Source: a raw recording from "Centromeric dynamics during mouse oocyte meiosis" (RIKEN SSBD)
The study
The collection holds confocal time-lapses of mouse oocytes in meiosis, on SUMO, PIAS ligases, Sgo2 and PP2A at centromeres, and on centromeric cohesion.

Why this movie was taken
It is one of several recordings of oocytes expressing mEGFP-Rec8f-mCherry-CENP-C, a fusion placed at kinetochores. Rec8 is a meiotic cohesin subunit; by its name, the fragment joining the two tags is cleavable, so comparing the tags can report whether it is intact. Companion movies use a non-cleavable version, Rec8f(nc). Left: fluorescence, green mEGFP and magenta mCherry (overlap looks white), probably both on the fusion; the archive's own colour key seems copied from another set. It is a maximum projection of only 5 planes 3.9 µm apart, so kinetochores can be missed. Right: transmitted light, middle plane. 165 frames, about 2.03 min apart, 0 to 332.8 min; field 35 µm, 0.138 µm per pixel. The meiotic stage at the start is not recorded. Whole-field jumps are probably microscope re-centring. Images are smoothed, with fixed contrast per channel; bleaching is uncorrected; 2 frames are missing and black.

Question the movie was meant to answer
How do the green and magenta signals at kinetochores compare over time as the oocyte goes through meiosis, and does their relation change?

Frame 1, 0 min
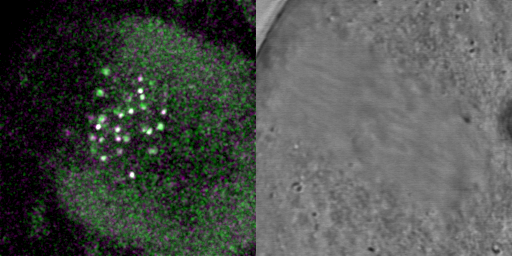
The system is a mouse oocyte carrying its chromosomes through meiosis, with a separase reporter anchored at its kinetochores. In meiosis I, cohesin containing Rec8 holds paired homologues together as bivalents. From other work, once the anaphase-promoting complex destroys securin and cyclin B, separase cuts phosphorylated Rec8 along the arms; Sgo2 and PP2A keep centromeric Rec8 dephosphorylated, so sister centromeres stay joined until meiosis II. Here CENP-C should anchor mCherry at the kinetochore while the Rec8 fragment links it to mEGFP. If separase cuts the fragment, mEGFP should leave and mCherry should stay; bleaching could also dim either tag.

Now the kinetochores carry both tags at most of the roughly two dozen visible foci, so the reporter appears largely intact. Some foci are richer in one tag, but depth, noise or slight channel offset could explain that, so it is not evidence of cleavage. The oocyte has probably already broken down its nuclear envelope: no nucleus is visible, and a smooth, faintly fibrous zone that excludes granules, probably the spindle, reaches toward the cortex. Kinetochores scatter within it over 10 µm or more, with no two separated sets, which fits prometaphase or metaphase I before segregation, though the stage remains inferred.

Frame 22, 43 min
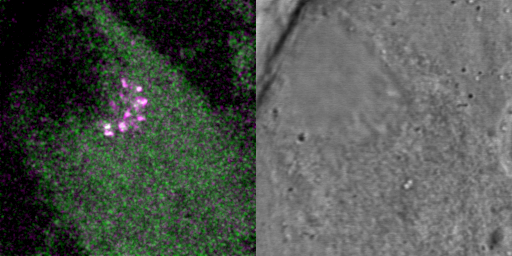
By 18 min the oocyte entered anaphase, probably anaphase I, and then began to pinch off what is probably the first polar body. One field of kinetochores was parting into two sets at 18 min; these lay about 14 µm apart at 20 min and roughly 30 µm by 28 min. From 24 min a line crosses the granule-free zone between the sets and becomes a distinct cell edge by about 30 min, as expected of the cleavage furrow, so the outer set goes to the polar body and the set now in view stays in the oocyte. It is packed into a band about 8 µm long.

The tags diverged at the same time. Kinetochores carried both until 16 min; mEGFP then fell by about half within some 6 min, and mCherry has dominated since 22 min, in both sets. Because mCherry hardly changed, focus or kinetochore loss cannot explain this, and the diffuse cytoplasmic mEGFP did not fall, which argues against bleaching. The coincidence with separation favours separase cutting the Rec8 fragment and freeing mEGFP. Paler foci may keep some intact reporter. In other work Rec8 at the centromere itself is also cut during meiosis I while pericentromeric Rec8 is protected (PMC8629431), so a kinetochore reporter may sit outside the Sgo2–PP2A shield; native cohesin is not labelled here.

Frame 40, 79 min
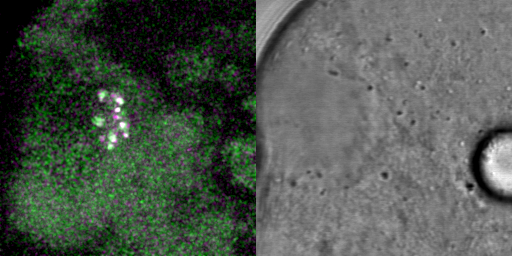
The kinetochores are regaining mEGFP, so intact reporter is probably rebuilding at them after the anaphase cut. From 43 to about 61 min mCherry still dominates, with a few paler foci; by 67 min several foci are clearly richer in mEGFP, and by 79 min most carry both tags and a few are greenest. Bleaching cannot reverse, so this recovery weakens it as the main cause of the earlier loss. Probably separase activity has fallen as securin and cyclin B–Cdk1 return after meiosis I, while new or cytoplasmic uncut fusion loads at the kinetochores. Some mCherry dimming may also add to the shift.

The kinetochores stay in one group, about 7 to 9 µm long and now looser, with no second separation. They remain at the inner edge of the granule-free zone, with no nucleus visible. This fits passage toward meiosis II without an interphase, but a metaphase II plate is not yet evident.

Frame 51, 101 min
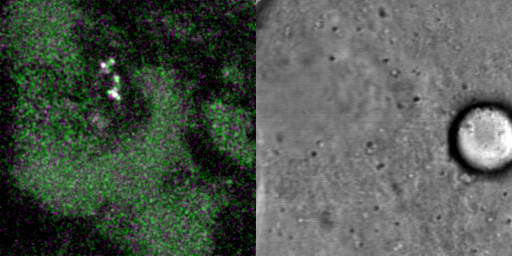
The kinetochores now hold both tags steadily, so the reporter remains largely intact and there is no sign of a second cleavage. From 83 to 101 min most foci carry mEGFP and mCherry together, with a few richer in mEGFP, so the recovery seen by 79 min has lasted. This fits low separase activity between the divisions. Diffuse signal in the cytoplasm could include a pool of uncut fusion, perhaps still translated from injected mRNA.

The kinetochores seem to lie in a ring or a tilted double row without segregating. They form an arc by 89 min, and two files about 3 µm apart, close at one end, are plain at 93 and 97 min. At 95, 99 and 101 min much of one file shrinks to a faint blur and a single short row of about 5 µm is left. Appearing and fading within 2 min is too quick for rearranged chromosomes, so the two files probably lie at different depths and drop in and out of the sampled planes. This could be a ring of chromosomes seen edge-on, or sister kinetochores beginning to bi-orient on a meiosis II spindle; sister pairs cannot be matched here. The files do not move further apart, which argues against anaphase.

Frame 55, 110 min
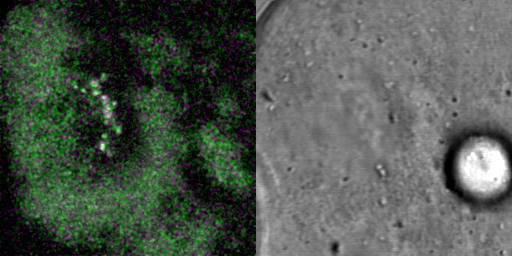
The kinetochores are holding a single, uneven row with both tags on most foci, so the reporter still looks largely intact and nothing suggests a second round of separase activity. The earlier suspicion about missing kinetochores gains support: beyond the short row at 101 min lay a faint cluster, which sharpens by 106–108 min. By 110 min many more foci fill a row about 10 µm long, so the apparent lengthening is probably mostly kinetochores entering the sampled planes.

The row lies within a zone depleted of diffuse cytoplasmic fusion, probably the spindle region. Seen from the side, this could be a metaphase II plate being assembled, but several foci lie off the row at one end, so alignment looks incomplete or the plate is tilted. The two files seen earlier are no longer distinct, which again argues against segregation. Foci at 110 min are dimmer and some richer in mEGFP; with a different set in focus, that is not clear evidence of further reporter loading.

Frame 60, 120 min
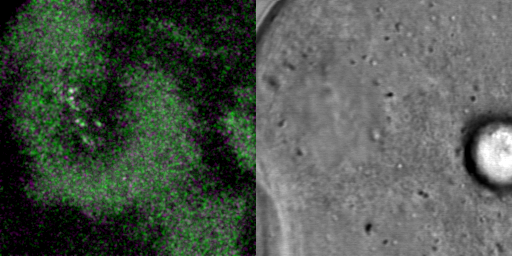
The oocyte keeps its chromosomes gathered in one row, probably an incomplete or tilted metaphase II plate, and shows no sign of starting anaphase II. Through 118 min the kinetochores form a fairly straight band about 10 µm long in the zone depleted of diffuse fusion. The stray foci at one end are less obvious, but alignment is still uneven. Some foci lie 2–3 µm apart across the row, which could be sister kinetochores pulled toward opposite poles or simply neighbours in a tilted plate.

Most kinetochores still carry both tags, so the reporter looks largely intact. At 120 min fewer foci are visible and both tags are dim, only one frame after they were bright. Separase cutting should remove mEGFP while leaving mCherry, so this drop is more likely kinetochores leaving the sampled planes. A hold before anaphase II would fit the metaphase II arrest that awaits fertilization, known from other work, though the arrest itself is not yet shown.

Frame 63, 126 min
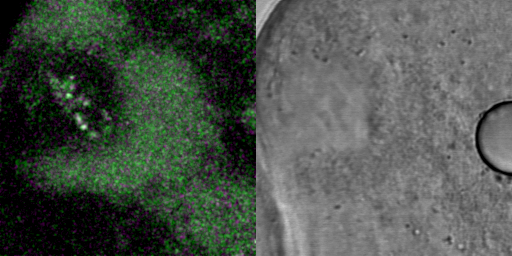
The oocyte keeps its chromosomes gathered within the probable meiosis II spindle without separating them. More kinetochores are visible again at 122 min, with both tags brighter together. This rapid return supports the earlier reading that the dim frame at 120 min reflected kinetochores leaving the sampled planes, not loss of the fusion.

Most foci still carry mEGFP and mCherry, and no lasting shift toward mCherry like that at anaphase I appears, so there is no sign that separase is cutting the reporter again. By 126 min the kinetochores form an uneven row about 10 µm long, with a few foci 2–3 µm to one side. These may belong to a tilted plate or to chromosomes not yet aligned; they do not form a second, retreating set. The row lies in the granule-poor zone near the cortex, which also contains less diffuse fusion, as expected if the spindle excludes organelles and some cytoplasm. Faint streaks there could be chromosomes or spindle fibres.

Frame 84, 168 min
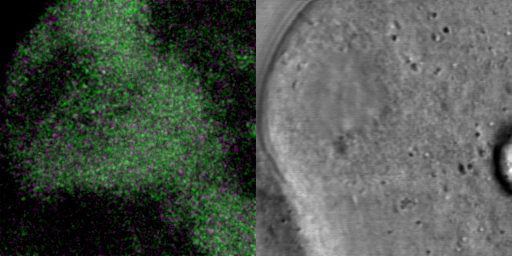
The oocyte's chromosomes lose their row-like arrangement without splitting into two sets, so anaphase II is still not evident. By 134 min a row remains, but other kinetochores lie across an area about 10 µm wide, and by 140 min they are widely scattered in a rounded, granule-poor zone. The spindle has probably turned so that its plate is seen more face-on; chromosomes losing alignment is the alternative.

Most foci still carry both tags through 146 min, with only individual ones richer in one. From 150 to 166 min both tags are dimmer, yet a dozen or more foci remain, and at 168 min they almost vanish within one frame. Separase cutting should spare mCherry, and the diffuse cytoplasmic fusion stays bright, which argues against general bleaching. As diffuse signal fills much of the formerly dark zone at the same moment, the spindle has probably left the sampled planes; release of the fusion from every kinetochore within 2 min is less likely.

Tagged foci outside the oocyte at 128–144 min lie in a rounded neighbouring cell, probably the first polar body. They carry both tags, several richer in mEGFP. If they are the set that lost mEGFP at anaphase, the reporter has been rebuilt there too, so the polar body presumably kept its own supply of uncut fusion.

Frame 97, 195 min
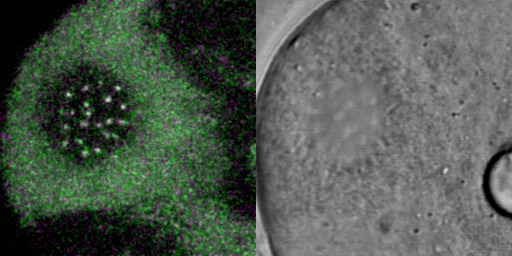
The oocyte holds its chromosomes in a plate-like arrangement that is now probably seen end-on, along the meiosis II spindle axis, with no sign of anaphase II. About 20 kinetochores are back one frame later, at 170 min, vanish once more at 175 min, and return from 177 min, staying fainter through 183 min. From 187 min about 20 or more lie scattered over 8–10 µm, inside a rounded zone that excludes granules and diffuse fusion. Pale patches in that zone are probably the chromosomes, and no nuclear envelope is evident. A mouse metaphase II plate has 20 chromosomes, so sister kinetochores may overlap along the viewing axis, though the count is approximate.

Such rapid loss and return supports the spindle slipping out of the sampled planes at 168 and 175 min and nearly rules out release of the fusion. It also favours a turned plate over lost alignment. Most kinetochores carry both tags, especially by 195 min, so separase is probably still restrained. In the probable first polar body a single weak focus is mCherry-rich at 179–183 min, but foci there at 175–177 min carry both tags, so it is no evidence of lasting cut reporter.

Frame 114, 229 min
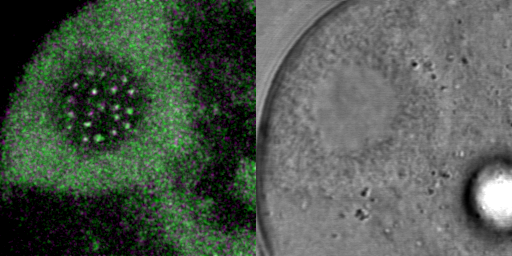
The oocyte holds its chromosomes in the meiosis II plate, still seen roughly end-on, with no sign of segregation for another 34 minutes. About 20 kinetochores remain spread over 8–10 µm inside the rounded zone that excludes granules and diffuse fusion. Individual foci shift, as expected of chromosomes jostling on a live spindle, but the group neither spreads nor collapses.

In this view anaphase II could hide, because sister sets would part along the viewing axis and overlap in the projection. The reporter is therefore the stronger evidence: most kinetochores keep both tags, and foci richer in one vary from frame to frame, with no general shift toward mCherry as at anaphase I. Separase is probably still inhibited. This strengthens the case for metaphase II arrest, which other work attributes to Emi2 restraining the anaphase-promoting complex until fertilization.

The probable chromosome patches fade from the transmitted view by 229 min, most likely through a focus change, since the kinetochores remain.

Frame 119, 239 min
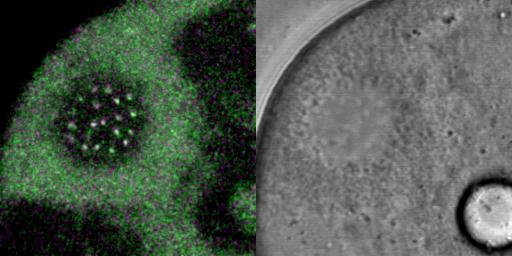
The oocyte keeps its chromosomes in the meiosis II plate, still seen nearly end-on, and shows no sign of anaphase over these 10 minutes. About 20 kinetochores remain spread over 9–10 µm inside the zone that excludes granules and diffuse fusion. They shift slightly but stay well spaced, mostly as single foci. This would fit chromosomes lying side by side, with each sister pair stacked along the spindle axis and pulled toward opposite poles, although the five widely spaced planes cannot resolve such pairs.

Most kinetochores carry both tags. Some are richer in mEGFP, notably at 235 and 239 min, but this varies between frames and is opposite to the mCherry shift expected from cutting. Separase therefore probably remains inhibited.

Pale patches, probably chromosomes, return at 231 and 239 min as focus changes, supporting the earlier view that their fading was optical rather than chromosome loss.

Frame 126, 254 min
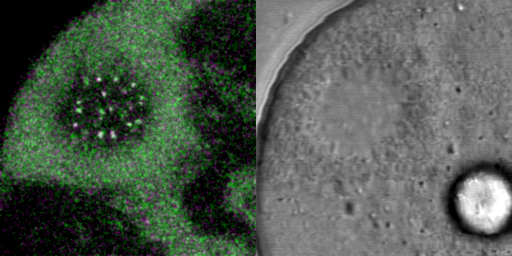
The oocyte keeps its chromosomes in the meiosis II plate for another 15 minutes, still without a sign of anaphase. About 20 kinetochores, seen nearly end-on, hold a spread of 8–10 µm inside the spindle zone that excludes granules and diffuse fusion. They shift against one another only slightly, as expected if microtubule attachments hold each chromosome in place while the plate stays under tension, though no microtubules are labelled.

Most kinetochores carry both tags, strongest at 248–250 min, so separase probably remains inhibited and the reporter largely intact. At 252–254 min some foci fade in both tags, unlike cutting, which should spare mCherry. A cytoplasmic droplet, probably oil left by microinjection, changes focus at the same time, so focal drift is the likelier cause of the fading. If it is injection oil, it supports the earlier suggestion that the fusion is made from injected mRNA.

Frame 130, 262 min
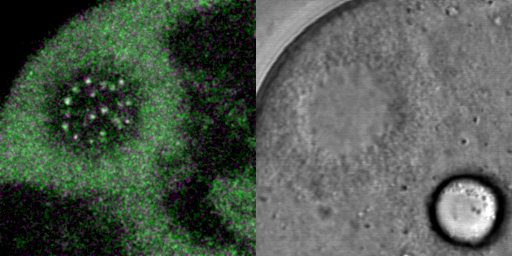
The oocyte still holds its chromosomes in the meiosis II plate, with no anaphase over these 8 minutes. About 20 kinetochores, seen nearly end-on, keep their 8–9 µm spread inside the roughly 12 µm spindle zone that excludes granules and diffuse fusion. They shift slightly relative to one another, but the group keeps its overall size and spacing.

The kinetochores that faded at 252–254 min are bright again in both tags by 256–258 min, which supports focal drift over loss of the fusion. Through 262 min most carry mEGFP and mCherry together, with only scattered foci richer in one. The reporter therefore probably remains largely intact, with separase still inhibited.

The steady mEGFP could reflect uncut fusion that stays bound or turnover that replaces it from the cytoplasmic pool. The tag balance cannot separate these, so weak cutting offset by new loading is not excluded.

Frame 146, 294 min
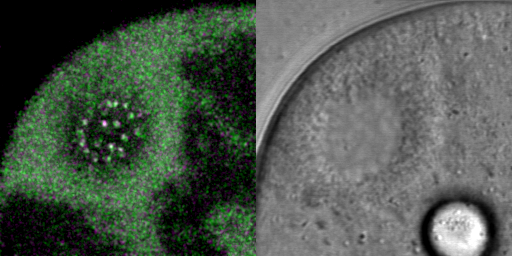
The oocyte keeps its chromosomes in the meiosis II plate for another 32 minutes, with no sign of anaphase. About 20 kinetochores, still seen nearly end-on, remain spread over 8–9 µm inside the rounded spindle zone. They shift relative to one another, and by 294 min many lie around the edge with only a few near the centre. This is probably chromosomes jostling within the plate, perhaps with a slight tilt, since the group neither collapses nor splits.

Most kinetochores carry both tags throughout. A few become richer in mCherry, such as some on one side at 272 min and one bright focus near the centre at 294 min, but the change does not spread to the whole set. At anaphase I, mEGFP fell by about half within some 6 minutes and stayed low for more than half an hour, so a similar wave of separase activity should have shown here. About 4.5 hours after anaphase I, this stability strengthens the case for metaphase II arrest, though slow cutting balanced by new loading remains possible.

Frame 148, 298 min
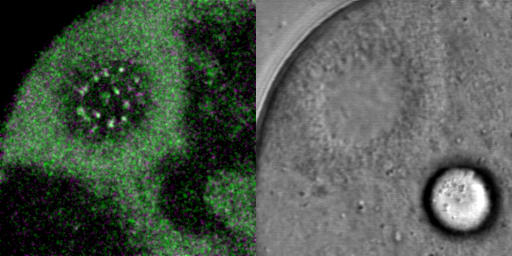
The oocyte keeps its chromosomes in the meiosis II plate, with no sign of anaphase over these 4 minutes. The kinetochores, still seen nearly end-on, stay spread over 8–9 µm inside the spindle zone, many around the edge and only a few near the centre. Faint streaks in the transmitted view at 298 min are probably chromosomes.

The mCherry-rich focus near the centre at 294 min does not stand out in that way at 298 min, when the foci there carry both tags or more mEGFP. That focus is therefore poor evidence of local cutting, since cleavage should last until new fusion loads; noise, or a different kinetochore coming into focus, explains it more simply. The droplet's focus changes at 296 min and returns by 298 min, so brief changes in individual foci need caution. The set as a whole keeps both tags, so separase probably remains inhibited.

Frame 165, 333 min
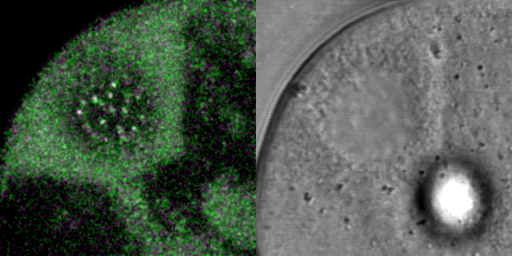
The oocyte holds its chromosomes in the meiosis II plate to the end of the recording, about 5 hours after the probable anaphase I, with no visible second division. About 20 kinetochores, still seen nearly end-on, stay spread over 8–9 µm inside the spindle zone. They are clearest at 317 min as well-spaced single foci, and change neighbours only modestly.

Most kinetochores carry both tags, some richer in mEGFP at 304–317 min, so nothing resembles the mCherry shift at anaphase I. By 333 min they are dimmer in both tags while diffuse fusion appears within the spindle zone; the droplet is out of focus, so focal drift is likelier than fusion loss.

Across the movie, the tags diverged once, as chromosomes segregated, then came back together and stayed so. This fits one burst of separase activity, reloading of intact fusion, and probably metaphase II arrest awaiting fertilization. In two oocytes with the non-cleavable fragment the kinetochores segregated with the tags still in balance, while a second cleavable oocyte repeated the mEGFP loss and recovery, so cutting of the Rec8 fragment is now well supported.

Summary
The oocyte uses separase to release chromosomes in two steps: in meiosis I it opens arm cohesin, while in other work Sgo2–PP2A protects pericentromeric Rec8 until meiosis II, although Rec8 at the centromere itself is already cut in meiosis I (PMC8629431). Here a Rec8 fragment links mEGFP to mCherry-CENP-C, so cutting should remove mEGFP and leave mCherry on kinetochores. From 0 to 16 min the kinetochores carried both tags within a probable meiosis I spindle. By 18 min they were splitting into two sets, about 30 µm apart by 28 min, a furrow formed between the sets from 24 min, and mEGFP fell by about half within some 6 min while mCherry stayed. The retained kinetochores regained mEGFP gradually from about 55 to 75–80 min, probably by reloading of uncut fusion. They formed an uneven row by 110 min, probably the metaphase II plate, slipped out of view for single frames at 168 and 175 min, and were viewed nearly end-on by 195 min. About 20 kinetochores then held a spread of 8–10 µm to 333 min, with both tags and no second segregation, as expected of metaphase II arrest, in which Emi2 restrains the anaphase-promoting complex (PMC1794241).

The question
The movie answers this largely. Kinetochores carried both tags through 16 min; mEGFP fell as they separated, and mCherry dominated from 22 to about 61 min, most strongly at 30–47 min, when mEGFP relative to mCherry was less than half its starting value. The tags were back in balance by 75–80 min and stayed together at 110, 195, 254 and 333 min, with mEGFP even slightly richer than at the start. The diffuse cytoplasmic signal shifted the same way, so the late excess need not concern the kinetochores. The relation therefore changed once, at probable anaphase I, then recovered. Bleaching does not explain the loss, since cytoplasmic mEGFP did not fall and the kinetochore signal came back. Dimming at 120, 168, 175 and 333 min affected both tags, so focus probably explains it. In two non-cleavable Rec8f(nc) companions the kinetochores segregated without any change in tag balance, and a second cleavable oocyte repeated the loss and recovery. Together these strongly support cutting of the Rec8 fragment, with separase the expected protease; separase itself was not manipulated, contrast was set separately for each movie, and anaphase II was not seen.

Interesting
1. Kinetochores regained mEGFP within about an hour of anaphase I, and foci in the probable first polar body carried mEGFP again by 130–144 min. Intact fusion may load onto CENP-C sites between the divisions, replacing or joining cut molecules, with the polar body drawing on its own share of cytoplasm. The recovery is clear; its mechanism is a guess. Photobleaching mEGFP at selected kinetochores, with and without cycloheximide, would separate exchange from new synthesis.

2. The plate changed from a side view (110 min) to a nearly end-on view (195 min). The meiosis II spindle may have rotated relative to the cortex, or the whole oocyte may have rolled. In other work the arrested spindle is held parallel to the cortex (PMC8448345), which an end-on view of a spindle lying along the oocyte's side would also fit. I am fairly sure of the changed view, not of its cause. Labelled tubulin and cortical actin in full stacks, with actin inhibition, would distinguish these.

3. Diffuse fusion is concentrated in cytoplasm around the spindle, with large, sharply bounded darker regions beyond it (195–333 min). The brighter cytoplasm looks more granular, so organelles may accumulate there, as membranes and mitochondria do around the meiosis I spindle in other work (PMC6959240); autofluorescence or sampling depth could contribute. I have low confidence. Imaging a mitochondrial dye alongside uninjected oocytes would test this.

